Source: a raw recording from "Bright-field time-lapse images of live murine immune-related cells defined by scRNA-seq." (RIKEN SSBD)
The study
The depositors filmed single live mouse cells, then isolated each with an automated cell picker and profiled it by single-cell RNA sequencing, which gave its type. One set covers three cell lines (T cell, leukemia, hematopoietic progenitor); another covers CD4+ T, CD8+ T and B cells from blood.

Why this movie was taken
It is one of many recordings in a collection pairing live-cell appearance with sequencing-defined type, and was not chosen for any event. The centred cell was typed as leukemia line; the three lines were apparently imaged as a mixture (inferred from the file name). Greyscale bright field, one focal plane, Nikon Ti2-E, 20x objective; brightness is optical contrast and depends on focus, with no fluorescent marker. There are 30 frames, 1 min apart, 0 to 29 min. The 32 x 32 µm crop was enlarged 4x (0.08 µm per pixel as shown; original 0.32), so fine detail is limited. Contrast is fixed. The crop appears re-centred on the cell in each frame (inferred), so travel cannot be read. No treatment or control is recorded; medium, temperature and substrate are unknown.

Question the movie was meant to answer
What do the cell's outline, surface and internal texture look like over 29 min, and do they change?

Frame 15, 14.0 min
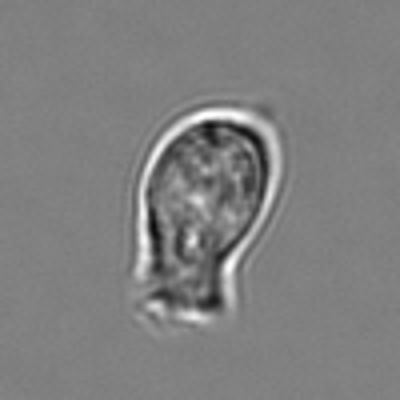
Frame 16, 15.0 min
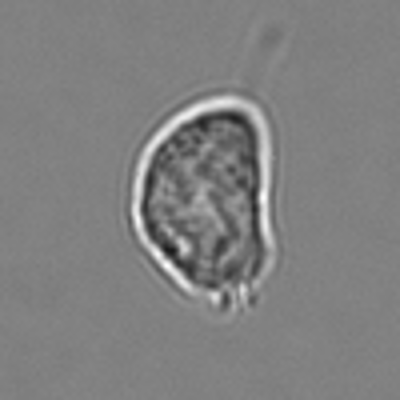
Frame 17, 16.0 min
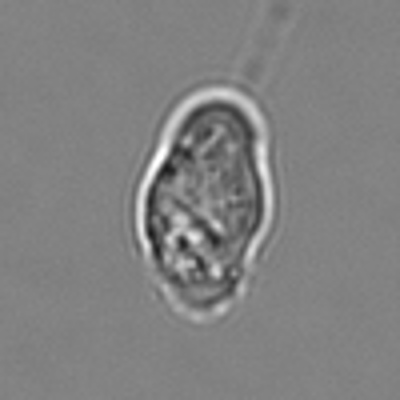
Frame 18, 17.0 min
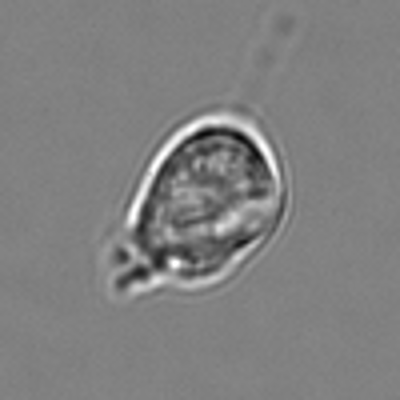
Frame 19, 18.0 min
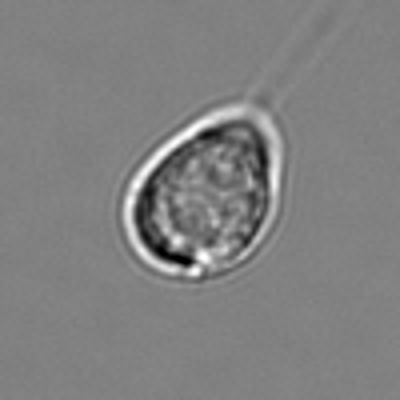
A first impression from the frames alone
Out-and-back trip along one tether, with the cell settling over its own anchor. Seen: the outer smudge stays within about 1 µm on the background while the cell leaves, reaches about 24 µm from its start, and comes back along nearly the same line, ending within about 1 µm of its first position. Known: retraction fibres are often left behind or broken by migrating cells. Inference: here the attachment may act as a reversible leash limiting how far the cell explores and defining a home site. One excursion cannot separate this from a chance reversal.

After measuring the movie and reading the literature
Leukemia cell returns to its own anchor point
In one of six movies, a mouse leukemia cell crawled about 24 micrometres from a fixed point joined to it by a thin straight strand and then came back onto that point; whether the strand pulled it back was not tested.

The test that would establish a leash, cutting the strand or comparing returns in many cells with and without one, could not be run. In the six cells available the count does not favour it: one cell with a long anchored strand returned, and of five without one resolved, one also returned (11 µm out, back to 0.8 µm). Two others dispersed and two barely moved. The claim is therefore limited to one excursion by one cell.

That excursion is real. Crops are re-centred, but a faint background pattern registers them to a median residual of 0.05 µm, and a flipped control fails. The crop, the 4x enlargement and the single focal plane could not create the trip, since the body moves relative to both the pattern and the outer node. They do limit the account: the crop hides the node in frames 19-22, the plane leaves it blurred, and lengths below the 0.32 µm native pixel are not meaningful. The node is fixed within 0.15 µm in frames 23-27 but sits up to 1.3 µm further out in frames 16-18.

The cell stays within 4.3 µm of that point in frames 1-14, reaches 24.3 µm at frame 20, drifts back to 13.0 µm by frame 27, moves 9.8 µm in one minute, and ends 0.4-0.9 µm from the anchor. It ends 2.4 µm from its first position, and its return path lies up to 3.7 µm from the outward one.

Tension in a retained retraction fibre or membrane tether is the best explanation, at about 60%. The strand shows no resolved bend in frames 16-22, and the longest step goes toward the anchor while the protrusion points away. Several measurements go the other way: two return steps follow the protrusion, one step moves away from the anchor, protrusion direction predicts little in any cell, and the strand is less straight on the return, up to 1.31 µm off in frame 25. Random-walk nulls make the landing unlikely, but the window was chosen after seeing it. Whether the cell was already held before frame 15 is unknown; the node is not visible then.

The record does not mention this. The nearest work opened is a review of neutrophil tethers, about 20 µm long and able to retract; stuck uropods, slingshot recoil, footprint-guided return and retraction fibres as a memory in mitosis are also known. What remains is one crawling leukemia cell that came back onto its own anchor: a new case of a known kind, cause untested.

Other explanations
1) Active crawling back along a passive strand or deposited footprint (as in PMC8257581). For: slow irregular return of about 1.6 µm/min in frames 20-27, two return steps along the protrusion. Against: return path up to 3.7 µm off the outward one, last step opposed to the protrusion. About 22%.
2) Chance reversal. For: plate8_80 returns from 11 µm to 0.8 µm with no long fibre resolved. Against: low probability under rough post hoc nulls. About 12%.
3) Strand is debris, matrix or part of another cell. For: origin is not visible, node shifts up to 1.3 µm in frames 16-18. Against: it appears as the body leaves and points to the body. About 5%; it could still pull.
4) Liquid flow out and back: no flow marker to test it. About 2%.
5) Stage motion or crop artefact: the body moves relative to both pattern and node. About 1%.

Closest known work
Nearest opened: PMC8230032, review of neutrophil tethers: about 20 µm long, viscoelastic, able to retract given time. Same: leukocyte strand of this length that can retract. Differs: mostly pulled by flow or by instruments, not by crawling. Left as new: one freely crawling leukemia cell whose body comes back onto the strand's anchor.
PMC8257581 (opened): MDCK cells return over their own footprints. Same: return over visited ground. Differs: no tether, hours, micropatterned tracks and areas.
PMC10431918 (opened): CD31-deficient neutrophils with undetached, elongated uropods. Same: rear held. Differs: no pull-back in the passages read.
PMC9630475 (opened): infected neutrophils elongate through a uropod retraction defect. Same: rear fails to retract. Differs: no pull-back in the passages read.
PMC6414652 (opened): slingshot recoil after rear adhesion failure. Same: sudden recoil. Differs: matrix fibres recoil, fibroblasts go forward.
PMC7614879 (opened): retraction fibres as memory of shape guiding respreading after mitosis. Same: fibres lead back to former ground. Differs: mitosis.
PMC9786993 (not opened; abstract): retraction fibres left behind by migrating cells.

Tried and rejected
Crop or stage artefact: rejected. Exact retracing of the outward path: not supported, gap up to 3.7 µm. End within 1 µm of the first position: not supported, 2.4 µm. Perfectly fixed node: only in frames 23-27; up to 1.3 µm off in frames 16-18. Protrusion direction as a predictor of movement: failed, mean cos 0.16 here and -0.11, 0.08, 0.20 in three other cells; in frames 19-21 the measure may include the strand. Return as unique to the fibre-bearing cell: failed, because of the plate8_80 loop; its short hairs gave no lasting fibre to a fixed node that I could follow.

